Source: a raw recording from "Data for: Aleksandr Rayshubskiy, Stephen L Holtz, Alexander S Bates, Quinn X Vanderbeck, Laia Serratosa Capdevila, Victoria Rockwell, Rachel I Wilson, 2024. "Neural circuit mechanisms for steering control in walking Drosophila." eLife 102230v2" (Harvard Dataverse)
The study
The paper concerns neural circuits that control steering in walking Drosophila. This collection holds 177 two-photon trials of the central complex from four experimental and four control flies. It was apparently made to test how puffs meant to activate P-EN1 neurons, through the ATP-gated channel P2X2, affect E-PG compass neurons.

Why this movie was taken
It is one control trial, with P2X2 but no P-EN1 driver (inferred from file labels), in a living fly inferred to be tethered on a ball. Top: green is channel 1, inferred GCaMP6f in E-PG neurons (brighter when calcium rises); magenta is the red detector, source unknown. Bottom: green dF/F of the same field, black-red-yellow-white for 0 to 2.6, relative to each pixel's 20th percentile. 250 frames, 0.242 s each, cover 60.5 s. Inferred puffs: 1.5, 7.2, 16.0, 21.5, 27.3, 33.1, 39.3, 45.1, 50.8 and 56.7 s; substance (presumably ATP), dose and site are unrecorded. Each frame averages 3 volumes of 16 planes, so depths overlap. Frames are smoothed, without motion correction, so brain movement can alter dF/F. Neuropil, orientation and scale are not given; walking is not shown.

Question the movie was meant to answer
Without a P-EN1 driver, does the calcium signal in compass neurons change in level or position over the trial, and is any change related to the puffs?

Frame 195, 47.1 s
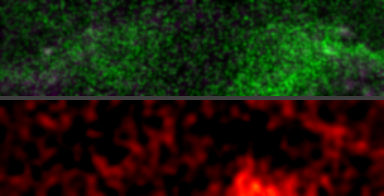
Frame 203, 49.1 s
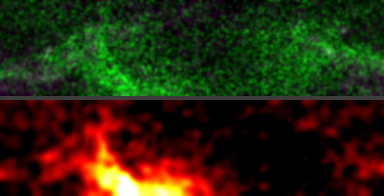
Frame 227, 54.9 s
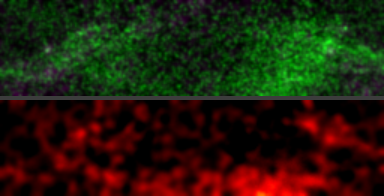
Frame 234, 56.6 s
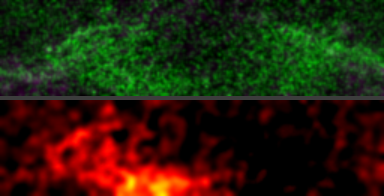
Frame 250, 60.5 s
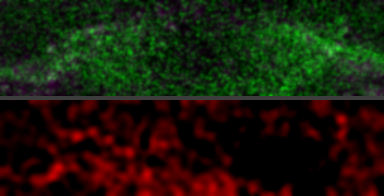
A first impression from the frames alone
Vacated E-PG group stays below its earlier quiet level, even after the visible bump has faded. Frames: from 49.1 s the patch body is an almost uniform dF/F void with a sharp boundary, darker than in most earlier lulls. Only its lower margin recovers, at about 54.9-55.4 s. The void remains at 60.5 s, when the opposite arm is only weakly active. Notes: raw GCaMP in the patch falls to about three quarters of its 19-27 s level, while the adjoining strand persists. Established: broad inhibition is thought to suppress E-PG cells outside the bump. Inference: the earlier lulls may be a weak bump held in place, so the network can keep its heading at low amplitude, and only true relocation shows the floor. Persistence at 60.5 s is unexplained: the bump may be strong but hidden below the field, or suppression may outlast the visible bump through after-hyperpolarisation or slow inhibition. The 20th-percentile baseline of the patch is probably set largely by this last 12 s, so the void should be judged on raw signal.

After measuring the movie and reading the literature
Quiet compass cells were probably still weakly active
In recordings from two flies, compass cells were dimmer after the compass signal had moved elsewhere than during earlier quiet spells, which suggests that in those spells a weak signal was still in place; no lasting suppression is needed to explain it, although calcium imaging cannot rule suppression out.

The fly's compass is a ring of E-PG cells in which one patch, the bump, is active. In this control trial the bump sits in one arm for 48 s, waxing and waning, then moves to the other. The first reader saw the deserted patch go darker than in earlier lulls and stay dark.

What could not be tested comes first. Planes are pooled, walking is not shown, and calcium cannot report hyperpolarisation, so the cause is inferred.

The raw signal confirms the drop. The patch averages 33.6-35.5 in lulls and about 24 once vacated. In 11 of 11 earlier lulls it stays above the vacated range, although one single frame of 198 touches it. The adjoining strand and red channel do not fall, and drift is 1-3 pixels with no step. The jet-black dF/F void is overstated by the baseline. Averaging over depth cannot easily make the drop, but it could let a bump that moved in depth lift the patch during lulls.

The lull comparison repeats in one other movie, from another fly: 7 of 7 relocations give 23.4-24.5, and 9 of 9 lull runs are higher, though only three are longer than a moment. A second trial of this fly shows the low floor for 25 s but has no long lull to compare. A third movie is mixed and two were not tested.

The reader's first inference is supported: lulls look like a weak bump in place. The excess has the bump's shape (r = 0.68 in separate frames, 0.66 after removing resting brightness) and survives split-half selection. The very deepest lulls match less well (0.41), so the bump may briefly vanish.

The second idea, suppression outlasting the bump, is not supported. The bump had not gone: a strip at the field edge stayed above its usual level. The bump returned at about 55 s and the patch rose to 37.9. The opposite arm, vacated in turn, did not undershoot, in one event. In this movie the floor ignores how bright the other arm is (slope -0.0006). Against that, in trial 14 it dips slightly as the other arm brightens (r = -0.27), so weak graded inhibition remains possible, as does inhibition saturated by any bump.

The source paper describes a spontaneously moving bump and discards trials where it fades. The nearest opened result is amplitude variation with turning (PMC5440168). What is left as new is small: where the bump stays put, a percentile baseline may contain a weak bump.

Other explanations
1. Suppression outlasting the bump (after-hyperpolarisation, slow inhibition), about 5%. For: floor persists to 60.5 s. Against: re-excitation at about 55 s; no undershoot of the opposite arm (1 event); the bump was not gone. Calcium cannot show hyperpolarisation, so this is not closed.
2. Inhibition during any bump, holding vacated cells below true rest (nearly saturated, perhaps slightly graded), about 15%. For: standard in ring models; slope -0.12 in fly04_trial14. Against: slope about zero here. A flat floor does not separate this from no room to fall; needs voltage recording.
3. During lulls the bump moved in depth or out of the field, its blurred light lifting the patch, rather than staying parked, about 15% as a contributor. For: 16 planes averaged, ring extends out of field. Against: excess matches the bump's in-plane shape; nothing at the lower edge in deep lulls.
4. A strong bump hidden below the field late in the movie, about 25% as a contributor; compatible with the main account.
5. Brain shift or focus change, about 3%. Against: drift 1-3 px with no step, strand and red stable, re-excitation, repeats. Pure axial shift not excluded without planes.
6. Bleaching, under 1%: sub-second, reversible.
7. dF/F baseline: true for the exaggerated void, false for the raw drop.
8. Puff effect, under 3%: the drop starts before the 50.8 s puff and over 3 s after the 45.1 s puff; fly02_trial17 has no logged puff (though its puff times are unknown).

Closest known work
Nearest opened: PMC5440168 (passages). Same: E-PG bump amplitude varies (with angular velocity) while width does not, and its model needs inhibition for a stationary bump. Differs: no comparison of lulls with vacated sectors in the passages seen. Left as new: only that comparison, in 2 movies from 2 flies.
PMC12279373 (opened; source): same cells and data, with moving and fading bumps; vacated floor not measured in passages read.
PMC8425968 (opened, passages): model and behaviour in which always-active ring neurons give global inhibition that sets bump width; compatible with a nearly constant floor; no calcium floor seen.
PMC10881393 (opened, passages): EPG imaging in walking flies; standing times excluded from several analyses; no floor analysis seen.
PMC5529380 and PMC5306390 (openings only): ring-attractor models with persistent activity.
PMC4704792 and PMC7753972 were requested but are not in the open collection, so print coverage is incomplete.

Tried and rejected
- Motion step: none at 49 s by block registration in green and red (the attempt in a check failed on a library argument).
- Graded cross-arm suppression: flat in the main movie, but weakly present in fly04_trial14 (r = -0.27), so not rejected there.
- Second bump during lulls: none in the field.
- Selection effect: split-half test keeps the lull excess.
- Lull excess as a brightness-scaled artefact: partial correlation with resting brightness -0.05.
- fly02_trial08 early frames rejected as field movement (registration r = 0.12); later partial shifts inconclusive.
- fly17_trial28 shows puff-locked brightening in one arm and was not used for the floor.

